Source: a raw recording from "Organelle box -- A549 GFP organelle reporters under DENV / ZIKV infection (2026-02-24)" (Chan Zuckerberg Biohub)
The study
Live human A549 lung adenocarcinoma cells, each well carrying one GFP-tagged organelle marker, were imaged in 3D every 6 h on a spinning-disk confocal under dengue virus infection, Zika virus infection or no infection (two control wells).

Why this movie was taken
It is one field of many, collected to follow organelle markers over time in infected and uninfected cells; nobody chose it for what it shows. It comes from dengue well C4. Left panel: GFP-tagged ATG101, a marker for autophagosome formation sites, as a maximum projection that may not span the whole cell depth, shown at reduced size with gamma 0.7; the brightest parts can saturate. Right panel: label-free phase of the same field, one plane, reconstructed from brightfield. Scale 0.352 µm per pixel. There are only 4 frames, at 0, 6, 12 and 18 h after the first frame; filming began a few hours after virus was added, exact delay and dose not given. No channel reports which cells are infected. Cells can move, divide or detach unseen between frames. Contrast is fixed; no correction for bleaching, drift or focus was added.

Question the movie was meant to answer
Do the distribution and brightness of the ATG101 reporter, and the shape and number of the cells, change over 18 h in a dengue-exposed well, and if so how?

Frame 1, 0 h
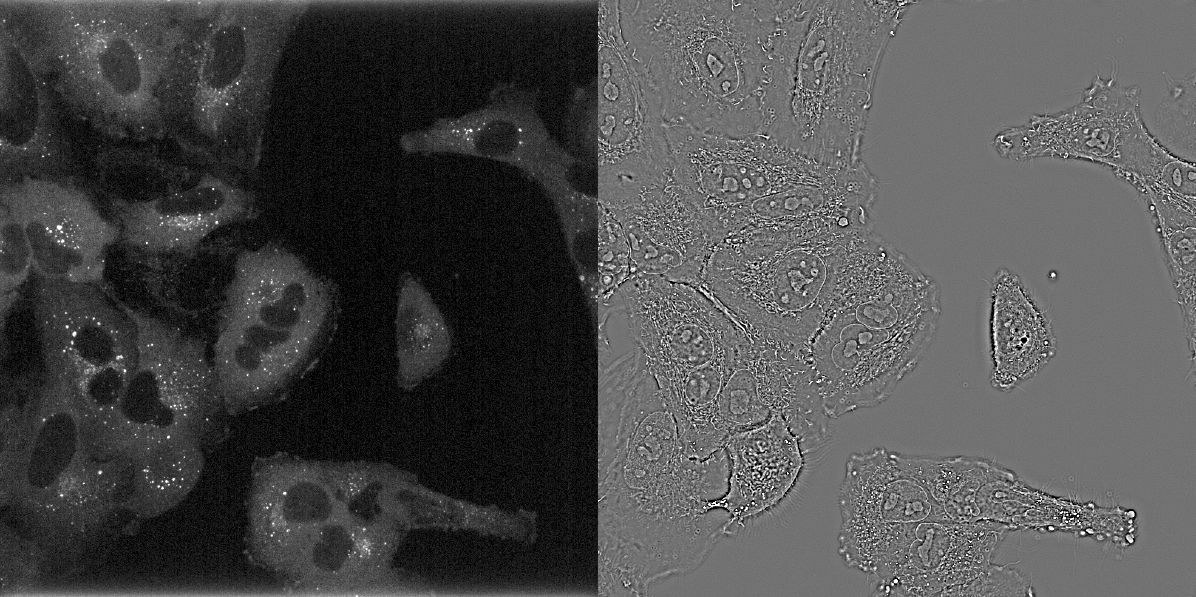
These A549 cells carry GFP-tagged ATG101, which with ULK1, ATG13 and FIP200 forms the complex that starts autophagy. From other work, this complex is mostly dispersed in the cytosol and gathers transiently into puncta, often next to the ER, where a new autophagosome membrane will form. Dengue remodels the ER into replication sites and, in other cells, induces autophagy and exploits it to mobilise lipid; it also disables some ER-phagy. The experiment asks whether initiation sites, or the cells themselves, change as infection could progress.

At this first time point the cells look largely healthy. Most are flat and spread in a sheet with a free edge, with clear nuclei and nucleoli in phase; a compact cell in the sheet and a small isolated one are more contracted, which need not mean infection. ATG101 is diffuse through the cytoplasm and largely excluded from nuclei, with puncta concentrated beside many nuclei, so some autophagy initiation is probably already under way. The largest spots could instead be reporter aggregates or autofluorescent lysosomes. Reporter level varies greatly, and some cells are nearly dark, probably reflecting uneven expression. One edge cell has several nuclei or a deeply lobed nucleus. Nothing here identifies infected cells, and hours of virus exposure precede this baseline.

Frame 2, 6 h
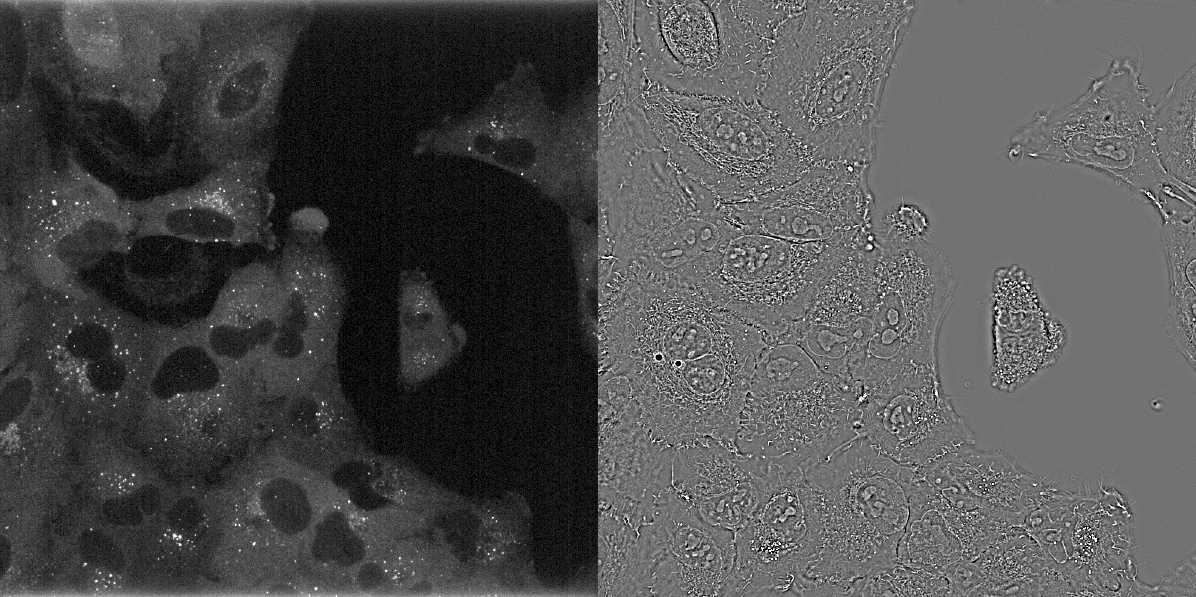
Over these six hours the cells behave mainly like a healthy, growing epithelium. The main sheet has advanced and closed the gap to the group below, so the two now form one continuous layer and cell-free area falls from about 39 to 29% of the field; migration, spreading and perhaps unseen divisions could all contribute. The edge cell I called multinucleate may have been two closely apposed cells, because its two lobed nuclei have moved apart and phase suggests a border between them. The compact sheet cell is gone, and flat nucleated cells fill its place, so it has probably re-spread or divided.

One cell at the top of the sheet is probably in mitosis: it has rounded up, phase shows no nucleus inside it, and ATG101 now fills the region a nucleus would exclude, with few bright puncta. In other cells, autophagy initiation is repressed during mitosis (PMC7138195), which would fit. A small round body at the sheet edge could instead be a dying cell or fragment.

Elsewhere ATG101 remains cytosolic with puncta beside nuclei. Bright puncta are somewhat sparser per cell area, but uninfected wells show a similar fall, so this need not be viral. One neighbouring cell with paired nuclei keeps its perinuclear cluster but its largest spots are smaller, which fits turnover, though projection depth could matter.

The isolated cell stays contracted and coarsely granular, with small beads at its margin. Its single ATG101 cluster has become two on opposite sides, suggesting division, two nuclei in one cell, or two overlapping cells. None of this establishes a dengue effect.

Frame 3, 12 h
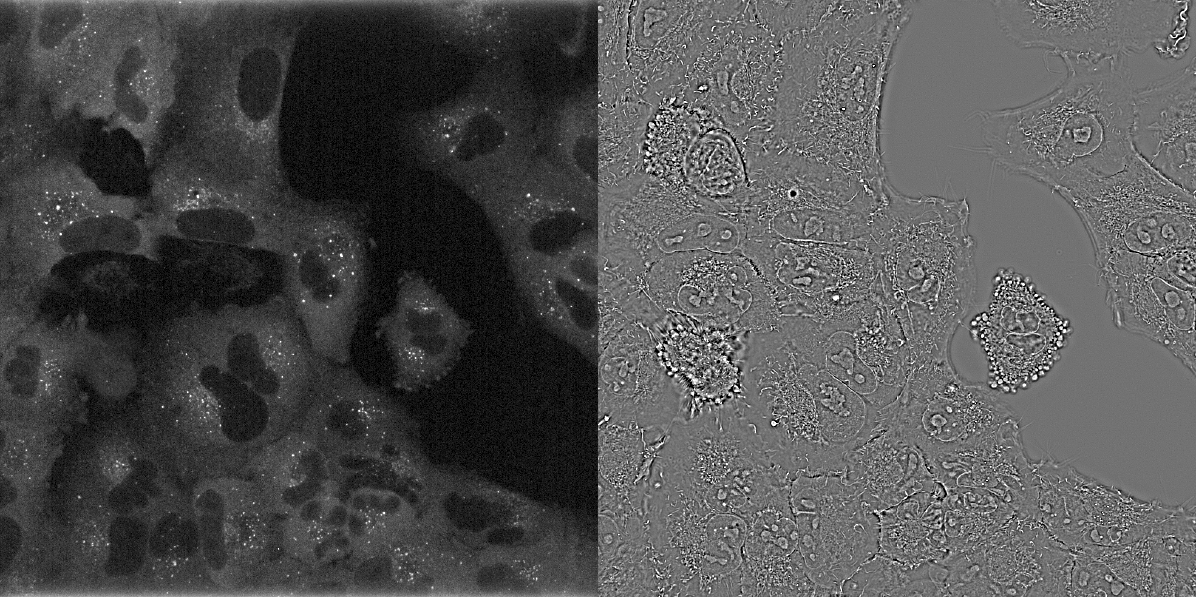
Growth and division now explain much of what might otherwise look like damage. In place of the rounded, reporter-bright cell at the top of the sheet lie two flat, similarly bright nucleated areas with ATG101 again excluded from nuclei, so that cell has probably divided. The lower reporter-poor cell has probably divided too, since two similarly dark cells lie side by side in its place; migration of the other dark cell is an alternative. Cells on both sides of the gap have advanced, reducing cell-free area to about 17% of the field, and the round body at the edge is gone, its fate unseen.

Two cells within the sheet are now compact and coarsely granular. One lies where the paired-nucleus cell was, is ringed by what look like retraction fibres, has lost almost all its ATG101 puncta and no longer excludes the reporter from a nucleus. That pattern favours mitotic rounding, although early death or out-of-focus height could mimic it. The other is nearly reporter-free, probably the upper dark cell after retracting or rounding. The isolated cell is broader than at 6 h and its beads are larger, suggesting blebbing or retraction; it contains two apposed nuclei, each with an ATG101 cluster on its outer side, so it is a binucleate cell or a pair, and has probably not lysed.

Elsewhere ATG101 puncta persist beside nuclei without build-up, so autophagy initiation shows no field-wide rise. Several lower cells contain many small reporter-excluding compartments, probably lobed nuclei or micronuclei, or vacuoles; similar cells occur in uninfected wells, so they need not be viral damage.

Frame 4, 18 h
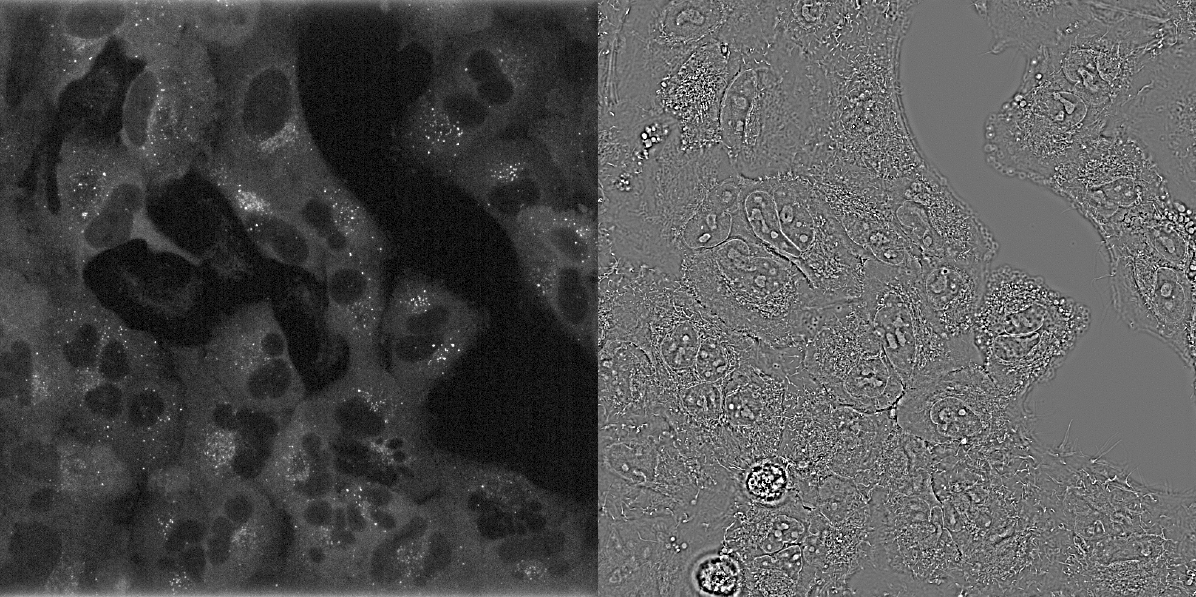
The layer keeps growing, and cells that looked stressed at 12 h have survived or been replaced by flat neighbours. At the site of the compact, puncta-free sheet cell, flat cytoplasm now surrounds four nuclei that again exclude ATG101, with puncta back around them. Re-spreading after division is the likely reading, though neighbours could have moved in. The isolated cell has flattened, but it still carries a low beaded margin; the advancing sheet has reached it while it stayed nearly in place. It keeps two nuclei, each with a bright ATG101 cluster, so its retraction was at least partly reversible and not a terminal event.

The upper reporter-poor cell has probably elongated. Three dark cells now lie where two did, so another division or immigration went unseen. Cell-free area falls to about 12% of the field, mostly because the main sheet advanced; the facing front moved forward mainly at its upper end.

ATG101 keeps its general pattern. The dense, fine-grained patch beside an upper nucleus is not new, because what is probably the same cell had one at every earlier time point. It probably marks organelles or initiation sites held near the cell centre. Bright puncta elsewhere are not building up.

Small reporter-excluding compartments persist and appear in more lower cells, making terminal nuclear fragmentation less likely than lobed nuclei, micronuclei or vacuoles. Two new small round bodies may be dying or mitotic cells. Uninfected wells also show rounded cells and subdivided nuclei, and nothing here marks infection, so no change can be assigned to dengue.

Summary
ATG101 belongs to the ULK1 complex, which starts autophagy. From other work, the complex gathers into puncta near the ER where autophagosomes form. Here ATG101 stayed mostly cytosolic and largely excluded from nuclei, with puncta beside many nuclei at every time point. Some puncta are probably initiation sites, but lysosomal autofluorescence or reporter aggregates could contribute.

At 0 h the cells formed a sheet, a separate lower group and a facing group across a gap. By 6 h the sheet and lower group had joined, and cell-free area fell from about 39% to 12% of the field by 18 h, mainly as the sheet advanced. Migration, spreading and probably division contributed. A cell at 6 h and another at 12 h rounded up, lost most bright ATG101 puncta and no longer excluded ATG101 from a nucleus; flat nucleated cells lay in their places six hours later, so both probably divided. The isolated cell showed two nuclei and two ATG101 clusters by 12 h, with a beaded margin that had flattened but not vanished when the sheet reached it at 18 h. Lower cells had lobed or subdivided reporter-excluding compartments, and two round bodies had appeared by 18 h.

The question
The movie answers the descriptive question partly. ATG101 kept the same general distribution, and its mean brightness over reporter-positive cells changed by less than about 10%. Bright puncta per cell area fell by roughly a third from 0 to 18 h, but three fields from the two uninfected wells fell by about 30 to 40%, while another dengue field fell by only about a tenth and a Zika field hardly changed. Bleaching, crowding or projection depth could cause the shared fall, and single fields cannot establish a virus effect. Cell cover and probably cell number rose, as cover did in the uninfected fields, although cells entering the field also count. Individual cells rounded and re-spread, without widespread rounding or loss. Whether dengue caused any of this is not answered: infected cells are unmarked, pre-exposure frames are absent, and puncta number does not measure autophagic flux.

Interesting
1. Rounded cells lost ATG101 puncta and nuclear exclusion, and flat nucleated cells followed. This fits the repression of autophagy initiation in mitosis reported in other cells (PMC7138195). Confidence is moderate, because out-of-focus height could hide puncta. Imaging every few minutes over the full cell depth with a chromatin label would test it.

2. Reporter-poor cells probably increased from two at 0 and 6 h to three at 12 h and four at 18 h, with three clustered at the end. They could be a proliferating lineage that has lost or silenced the reporter; immigration is an alternative. Confidence is moderate. Imaging every 10 to 15 minutes with a nuclear label would follow descent, and reporter genotyping would separate loss from silencing.

3. Lower cells increasingly show several rounded reporter-excluding compartments at 12 and 18 h. They could be lobed nuclei or micronuclei after faulty division, or vacuoles. Similar cells occur in uninfected wells, so dengue is not needed to explain them. I am confident of the pattern, less so of its identity. A DNA dye and lamin staining, with counts across infected and control wells, would test this.

